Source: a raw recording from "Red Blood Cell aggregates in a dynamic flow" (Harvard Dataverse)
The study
The authors developed an automatic method to detect red blood cell aggregates in microchannel flow. Human cells in their own plasma are sheared by a co-flowing stream. The collection covers two samples (#6 at 23 °C, #11 at 37 °C, so sample and temperature are confounded), three hematocrits and five flow rates, one recording each.

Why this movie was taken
It is the sample #11, 37 °C, 15% hematocrit, 20 µL/hr condition (listed shear rate 20.5/s). Transmitted light, 20X, cropped to the blood layer; entraining fluid above, wall below and right-to-left flow are inferred. Only the processed video exists. The tint is no stain or cell identity: it codes detected size in each frame, from indigo/blue (smallest) to red (largest), order inferred, limits unknown. Black circles appear to mark centroids. Touching or overlapping cells can be tinted as one object, so a colour change need not mean binding or break-up. 60 frames, 0.125 s apart (160 frames/s subsampled to 8/s), 7.4 s; about 0.54 µm/pixel (inferred). Individuals may not be trackable between frames. Motionless specks are probably dirt. Time since flow onset is unknown; no stimulus is recorded.

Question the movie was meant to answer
What sizes of red cell aggregate does the method detect in this flow condition, and how do they vary over time?

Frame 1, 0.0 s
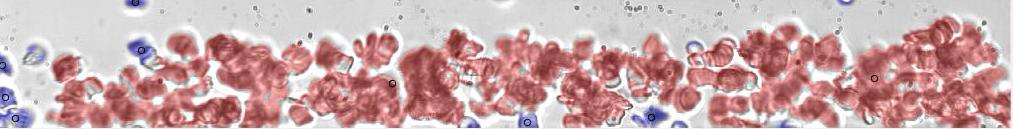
These are human red cells in their own plasma, flowing along a microchannel wall while a faster stream of entraining fluid shears them. Red cells are flexible, enucleated discs. In other work, fibrinogen and other large plasma proteins draw their broad faces together, by bridging or depletion, into stacks called rouleaux. This attraction is weak and reversible: low shear brings cells together and lets contacts persist, while stronger shear pulls them apart. At about 20 s⁻¹, formation and break-up probably compete, and the movie asks what aggregate sizes result and how they vary.

Now the cells form a crowded, ragged layer roughly 40–50 µm deep, and several lie side by side like short rouleaux. Nearly all fall in the largest size class, apparently as just two detected objects, each well over 100 µm long. A few small objects, probably single cells or little clusters, lie at the layer's edges. Plasma channels cut into the network, and in the close-up one separates two dense cell masses. Such gaps suggest loosely connected clusters rather than one solid aggregate, but touching or overlapping cells are merged by the detection, so this frame shows crowding more securely than adhesion.

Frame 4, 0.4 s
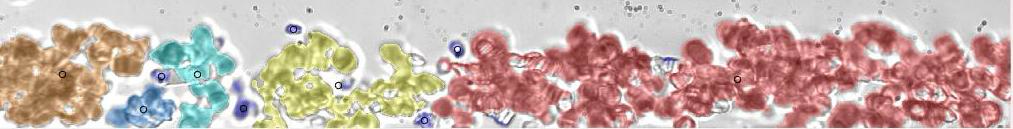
Flow is carrying new stretches of the cell layer into view, and the newly arrived part is less continuous. A small stack in mid-layer and a lone cell at the layer's upper edge can be tentatively followed right to left, at roughly 1 and 1.4 mm/s. If those matches hold, cells nearer the entraining stream slide past those below at a rate close to the listed shear. At this speed most of the cells seen at the start have left, so the drop in detected size cannot be read as those aggregates breaking up.

Plasma gaps open in the layer by 0.3 s, and by 0.4 s its downstream half registers as several mid-sized clusters with a few single cells between them. The cluster next to the upstream mass is lacy, joined by narrow runs of cells. Shear probably pulls hardest on such thin links, but uneven cell packing on arrival could look the same. Upstream, the dense mass still merges into one object about 300 µm long.

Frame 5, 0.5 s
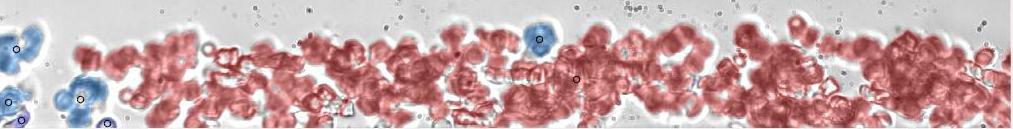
The dense upstream stretch of the cell layer has now moved into most of the view, so the detected size rises mainly because more of a crowded region is visible. The merged mass lengthens from about 300 to just over 500 µm and runs out of view upstream, making its true length unknown. Its ragged downstream front lies about 190 µm further on. The faster crest cells could cover nearly that distance, but cells at the mid-layer speed would cover only about 125 µm. Part of the front may therefore be the lacy cluster ahead, newly linked to the mass; no cell can be matched securely.

Ahead of it, a plasma gap now lies where a large cluster sat before, with clusters of a few cells around it. These are probably parts of the sparser stretch passing through; shear splitting a larger cluster is possible but not shown. Inside the mass, plasma pockets separate strings and clumps, and some cells look edge-on, suggesting a loose network of short stacks. A small object, perhaps two or three cells, rests against its upper edge yet counts separately, so narrow gaps strongly affect measured size.

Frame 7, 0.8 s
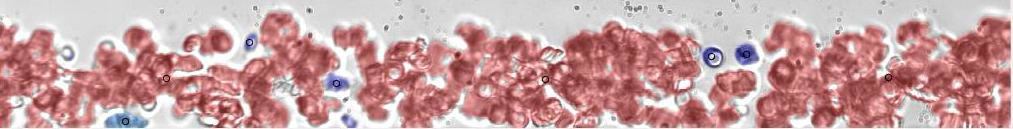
The flow still carries a crowded cell layer past, but its links no longer run from end to end, so detection now divides it into three large objects instead of one. At 0.6 s a single merged mass spanned nearly the whole view; by 0.8 s one complete cluster of roughly 225 µm lies between a downstream piece of about 180 µm, cut off by the view's edge, and a third running out of view upstream. Cells should travel about 125–175 µm between recorded frames, a quarter to a third of the view, so most of these cells were probably already in the merged mass an eighth of a second earlier. Some contacts among them have therefore probably been lost, but no gap can be matched securely, so shear parting weak links and changed overlap in depth remain equally possible.

The gaps are narrow, a cell or two wide, and hold isolated cells. One shows the pale centre of a biconcave disc seen face-on, close to another cell yet counted separately. Where the clusters were merged, thin strings of cells spanned plasma pockets. Such strings probably make detected size hinge on a few contacts, whether adhesive or just overlapping, while the packing changes little.

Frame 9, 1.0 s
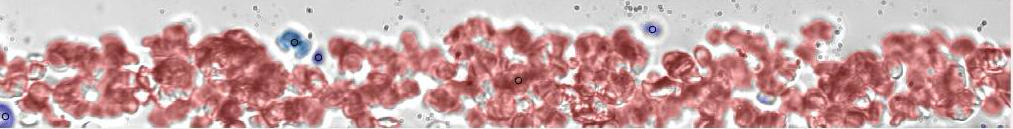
The crowded layer keeps streaming past, and the stretches now in view are linked from end to end, so detection rises from three large objects to a single one spanning nearly the whole view, about 500 µm or more. This reading is limited by the field's length. Likewise, the mid-sized cluster leaving downstream at 0.9 s is cut off by the edge, so its smaller class needn't mean a smaller aggregate.

A blurred lone cell above the layer can be matched from 0.9 to 1.0 s at about 1.2 mm/s, within the earlier estimates. A notch in the layer's upper edge seems to travel with it at a similar pace, still bridged by cells nearer the wall. Those links therefore probably last at least an eighth of a second, though overlap could mimic contact. In the close-up, a dark patch suggests cells stacked through the depth, where separate clusters would merge. The gaps seen at 0.8 s cannot be followed, so their closing by re-aggregation is not shown.

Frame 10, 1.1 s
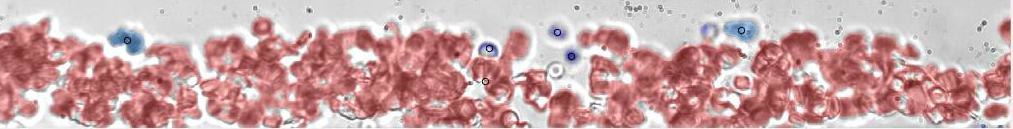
The cell layer is carried on downstream with its packing broadly kept, and it still registers as one object spanning the view, 500 µm or more. A compact two-lobed cluster riding in a notch of the crest can be tentatively matched about 90 µm further along, or 0.7 mm/s, slower than the lone cell above the layer an eighth of a second earlier. Its few cells stay together over that step, as adhering or simply neighbouring cells would. The darkest, most crowded clump may be the one now at the downstream end, but cells inside the layer rearrange too much to match securely.

Mid-view, a plasma gap opens through most of the layer's depth, leaving just a few cells near the wall to join the two halves. It may be the looser, lacy stretch seen further upstream at 1.0 s. In that case shear may have thinned it, but cells rearranging or shifting in depth could look similar. Either way, two dense regions probably count as one aggregate through a few contacts, so the method's size reflects connectivity more than adhesion. Inside the gap lie separate small objects, including an untinted ring-like one, perhaps a face-on cell that detection missed.

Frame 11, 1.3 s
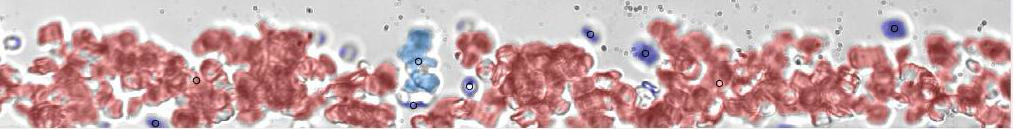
A stretch of the moving layer is now split nearly down to the wall, so detection falls from one merged object to two, roughly 210 and 325 µm long. Both run to the edges of view, so neither length is complete. Between them, a short upright cluster, probably a few cells, counts separately in a smaller class.

Where the earlier gap has gone is uncertain. If the layer moved about 90 µm, as the crest cluster did just before, that gap would lie at the new split. Then the few cells near the wall that joined its two sides have probably parted, through shear or lost overlap, and the upright cluster may be a piece of its upstream margin. If instead two small objects from the gap are followed about 120 µm downstream, the layer there is still bridged by cells near the wall and the split is a different loose stretch. In the close-up, slender, apparently edge-on cells lie side by side at a clump's edge, like a short stack, while a ring-shaped, probably face-on cell stands apart.

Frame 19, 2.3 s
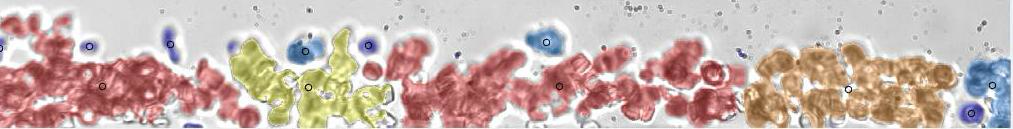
The layer now slows, thins and loosens as it travels, and for the first time one cell group can be followed well enough to suggest contacts being lost. A few cells protrude from a mid-sized cluster at 1.8 s, hang on by a narrow neck at 1.9 s, and ride separately above it from 2.0 s to 2.3 s. Shear probably pulled that exposed link apart, though lost overlap in depth could look the same.

The large mass downstream, about 235 µm long at 1.9 s, also loses its upstream end: one piece counts separately by 2.1 s, and by 2.3 s a further piece has joined it. Meanwhile the cluster that shed the lobe merges with cells upstream. Pieces thus trade neighbours, as weak, reversible adhesion would allow.

These matches give about 0.35–0.5 mm/s, against about 0.7 mm/s for the crest cluster followed at 1.0–1.1 s, so the flow has probably slowed. Over the same second the layer shrinks from about 47 to 40 µm deep and plasma takes up more of it. Fewer cells are being delivered, so some of the loosening is probably supply rather than shear breaking bonds.

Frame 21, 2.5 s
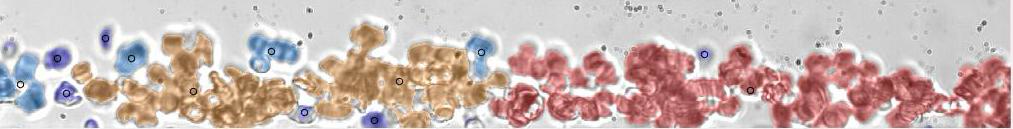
The cell layer keeps exchanging contacts as it travels, and detected size swings with them: most cells merge into two very large objects at 2.4 s, then divide into two clusters of about 115–120 µm and an upstream mass of at least 280 µm. A dark, rosette-like clump near the wall can be tentatively matched throughout at about 0.4 mm/s, supporting the slower speed estimate. Between 2.4 and 2.5 s its segment seems to separate from the cells downstream and join those upstream, so one contact is lost as another forms. Shear probably rearranges weakly held neighbours here, though changing overlap could do the same.

A small cluster riding above the layer at 2.3 s may be the lobe joined by a stalk from 2.4 s onward, which would be a capture by the layer.

At the downstream end, the dense mass has mostly flowed out, leaving small groups; one resembles a short, curved rouleau. Their appearance there need not mean that the mass dispersed.

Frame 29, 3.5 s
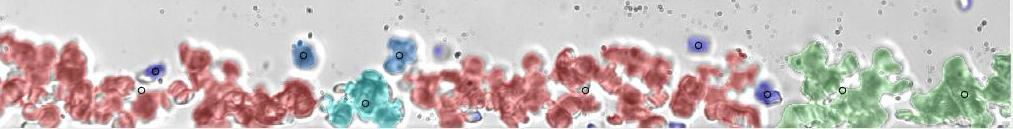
The cells break and remake many narrow contacts while moving as one layer, so detected size falls and recovers while the layer itself slowly grows thinner and sparser. At 3.0 s nearly everything merges into two objects of about 230 and 300 µm; by 3.1 s the layer divides into about seven clusters, the longest roughly 130 µm. Several groups match between these frames at about 0.3–0.35 mm/s, so much of this division occurs among cells already in view. It falls at weak spots, including a low strand near the wall and a sparse link that becomes a clear plasma gap. Shear probably pulls such links apart, though lost overlap in depth could look similar.

The reverse follows between 3.4 and 3.5 s: two clusters of about 75–85 µm apparently join into one of roughly 190 µm, while a neighbour loses its upstream end as a separate cluster about 40 µm long. Formation and break-up therefore both continue, but not in steady balance. From 2.5 to 3.5 s the layer's depth falls from about 39 to 35 µm and the share of it filled by cells drops by about an eighth. With fewer neighbours in reach, links probably fail more readily. Since the flow is now slower, stronger shear is an unlikely reason for the smaller clusters.

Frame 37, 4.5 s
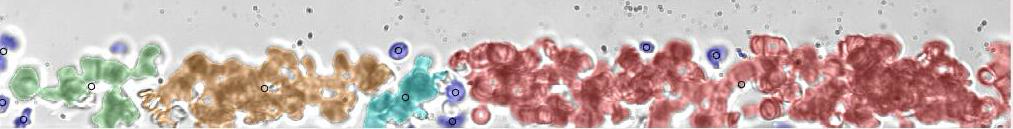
The entraining stream is shearing the layer from above, while the cells keep breaking and remaking contacts at the layer's sparsest stage. A lone cell in that stream can be followed from 3.5 to 4.1 s, speeding up from about 0.65 to 0.8 mm/s. Roughly 20 µm below it, a small object at the layer's crest speeds up alongside, from about 0.3 to 0.4 mm/s. The steady difference implies close to 20 s⁻¹, in line with the listed shear, just above the layer; shear among the packed cells may differ, and cells at other depths move at other speeds.

The cluster of about 190 µm at 3.5 s comes apart by 3.6 s into several smaller clusters, some near 60 µm, though most of its cells remain in view. Its contacts were therefore probably few or weak.

Between 4.0 and 4.1 s the reverse occurs upstream: a low string of apparently edge-on cells, resembling a short rouleau, comes to bridge two clusters into a mass of about 250 µm, whose downstream end seems to detach. By 4.5 s the flow has quickened and a denser stretch has arrived, merging into at least 300 µm, so that late rise is partly delivery rather than new adhesion.

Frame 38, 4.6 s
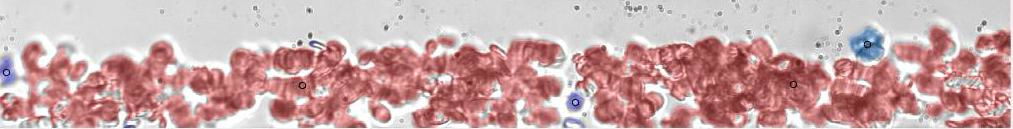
The cells still travel as one crowded layer, but their contacts appear to have been reshuffled: nearly all now register as two objects, about 300 and 235 µm long, each cut off by the view's edge. The darkest clump of overlapping cells and a plasma gap just downstream of it can be tentatively matched, both about 75–80 µm further along. That implies 0.6–0.65 mm/s, faster than my recent layer estimates.

If so, the mass of at least 300 µm at 4.5 s has lost a thin link that spanned this gap near the layer's crest; the gap now holds one separate, probably single, cell. The same mass seems to have joined the mid-sized clusters downstream. Shear could both stretch the weak link and press neighbours together, though changed overlap could look similar. The dense cells filling the close-up were carried in, not newly aggregated. A cluster of probably a few cells rides above the crest, most likely newly arrived.

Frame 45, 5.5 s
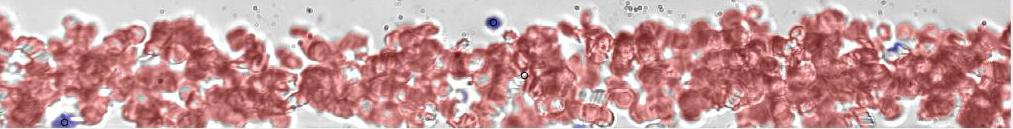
The cells now arrive faster and in a thicker layer, so they merge almost completely: by 5.5 s one object spans the roughly 540 µm view. The layer reaches about 55–60 µm from the wall, against about 45 µm at 4.6 s, so delivery and crowding probably explain more of this rise than new adhesion. Crest features can be tentatively followed at about 0.7–0.8 mm/s, so layer speed varies over the recording; a pump pulse or shifting interface could change both speed and depth.

Exchange continues at the crest. The cluster riding there at 4.6 s registers as part of the layer at 4.9 s, then probably separates again by 5.0 s alongside a second lobe. Such a brief contact fits weak adhesion, but also passing overlap. At 5.4 s a plasma gap splits the layer into about 320 µm and at least 200 µm; by 5.5 s the masses are rejoined, perhaps with remnants of the gap still visible. At this crowding, the method measures connectivity more than aggregate size.

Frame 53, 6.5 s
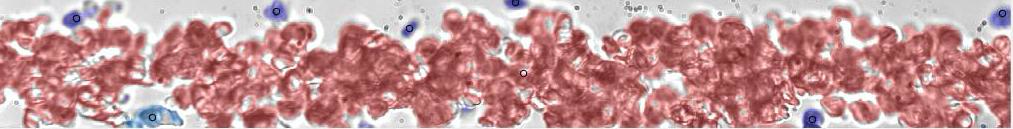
The faster, crowded flow persists, and the cells have become so thoroughly linked that one object spans the view almost throughout. The layer stays about 55–65 µm deep. Tentative matches give about 0.6 mm/s between 5.5 and 5.6 s and 0.8–0.9 mm/s between 6.0 and 6.1 s, so delivery still varies, and most cells seen at 5.5 s have left.

The clearest change is a loss of contact: a plasma gap below the crest at 6.0 s probably becomes the full-depth break at 6.1 s, leaving the downstream piece as a separate mid-sized object, although the view's edge truncates it. Shear may have parted its remaining bridge, but lost overlap could do the same.

Within the mass, banded groups of apparently edge-on cells look like short rouleaux. At 6.0 s the object's centroid falls in plasma, supporting an open network of clusters. By 6.5 s, isolated cells or small clusters ride above the crest and near the wall, with no sign of wholesale dispersal.

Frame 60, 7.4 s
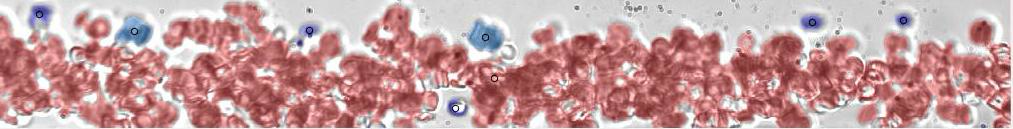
The flow seems to ease only at the very end, while the cells stay linked as one crowded layer. A blurred lone cell above the crest holds about 0.5–0.55 mm/s from 6.1 to 6.9 s, so it shows no slowing over that time; being out of focus, it may also ride in a slower plane. Two others, keeping their height and spacing, do about 0.35–0.4 mm/s by 7.4 s. The layer thins at the same time, from about 57 to 50 µm deep, with more plasma in it, as it did when the flow slowed near 2 s.

Most cells still merge into one view-spanning object. A break at 7.0 s leaves pieces of about 200 and 340 µm, each cut off by the view; one object registers again by 7.1 s, but rejoining of those same pieces cannot be traced.

At 7.4 s a curved row of face-to-face cells, resembling a short rouleau, arches over plasma at the crest yet counts with the layer, while two compact clusters beside the layer count separately. Shear may be peeling such groups outward. Small rouleaux thus probably persist inside detected objects whose size reports mainly crowding and a few contacts.

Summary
Human red cells in plasma travel along the wall while a faster stream shears them; the authors' companion study used buffered saline for it (PMC6053157). In other work, plasma proteins draw cells into weak, reversible aggregates that shear disperses (PMC9763627). Here the cells form a loose, plasma-riddled layer containing rouleau-like stacks, and its supply changes. The layer is deepest early at about 0.8 s (50 µm) and largely merged up to 1.1 s. It then slows, from roughly 0.7–1.4 mm/s before 1.2 s to about 0.3–0.45 mm/s at 2–4 s, while thinning to about 35 µm and losing over a third of its cell cover by 3.9 s. Groups lose and regain narrow contacts meanwhile: a lobe necks off at 1.9–2.0 s and is apparently recaptured at 2.4 s, seven clusters appear at 3.1 s, and clusters rejoin at 3.5 and 4.1 s. From 4.2 s the layer speeds up and deepens to 55–60 µm, about twice its lowest cover, linking across the view; it thins and slows again by 7.4 s.

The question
Partly answered. Detected objects range from single cells or small clusters, through clusters of about 40–130 µm, to masses of 170–400 µm and objects spanning the roughly 540 µm view. Size follows how much of the layer cells fill: the largest object has a median length near 200 µm at the sparsest stage (about 3.3–4.1 s) and spans the view when cover is highest (5.5–7.3 s). Around that trend it swings within an eighth of a second, as at 3.0–3.1 s. The smallest objects come while the layer is slow, so stronger shear is an unlikely cause of the decline. True adhesive aggregate size is unresolved, because cells overlap in depth, the view cuts large objects, and new cells keep arriving; the companion study also reports overlap and varying local hematocrit (PMC6053157).

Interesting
First, cell supply seems to set detected size. At equal cover, the recording at less than half this shear (7.5 µL/hr) shows no longer objects. The layer may sit near a connectivity threshold, where a few contacts link everything. Fairly sure of the link to cover; less sure why supply varies, perhaps unsteady pumping or a shifting interface. Washed cells in protein-free buffer, at matched cover and flow, would show how much linking needs adhesion.

Second, one lobe at the crest protrudes, necks, rides free and is apparently recaptured (1.8–2.4 s). Pulling two cells apart in plasma takes about 30 pN (PMC9763627), whereas shear near 20 s⁻¹ should load one cell by only a few piconewtons, so a whole lobe may be needed to lever a link open. Fluid without plasma proteins might also weaken crest links. The exchange is fairly likely, the causes speculative. Tracking at the original 160 frames/s, with and without plasma proteins in the entraining fluid, would test both.

Third, a curved rouleau-like row arches over plasma at 7.4 s, suggesting that stacks can bend without parting under shear. Low confidence, since it is a single view. Sparse membrane labelling with fast volumetric imaging could establish face-to-face contact and how long such stacks last.

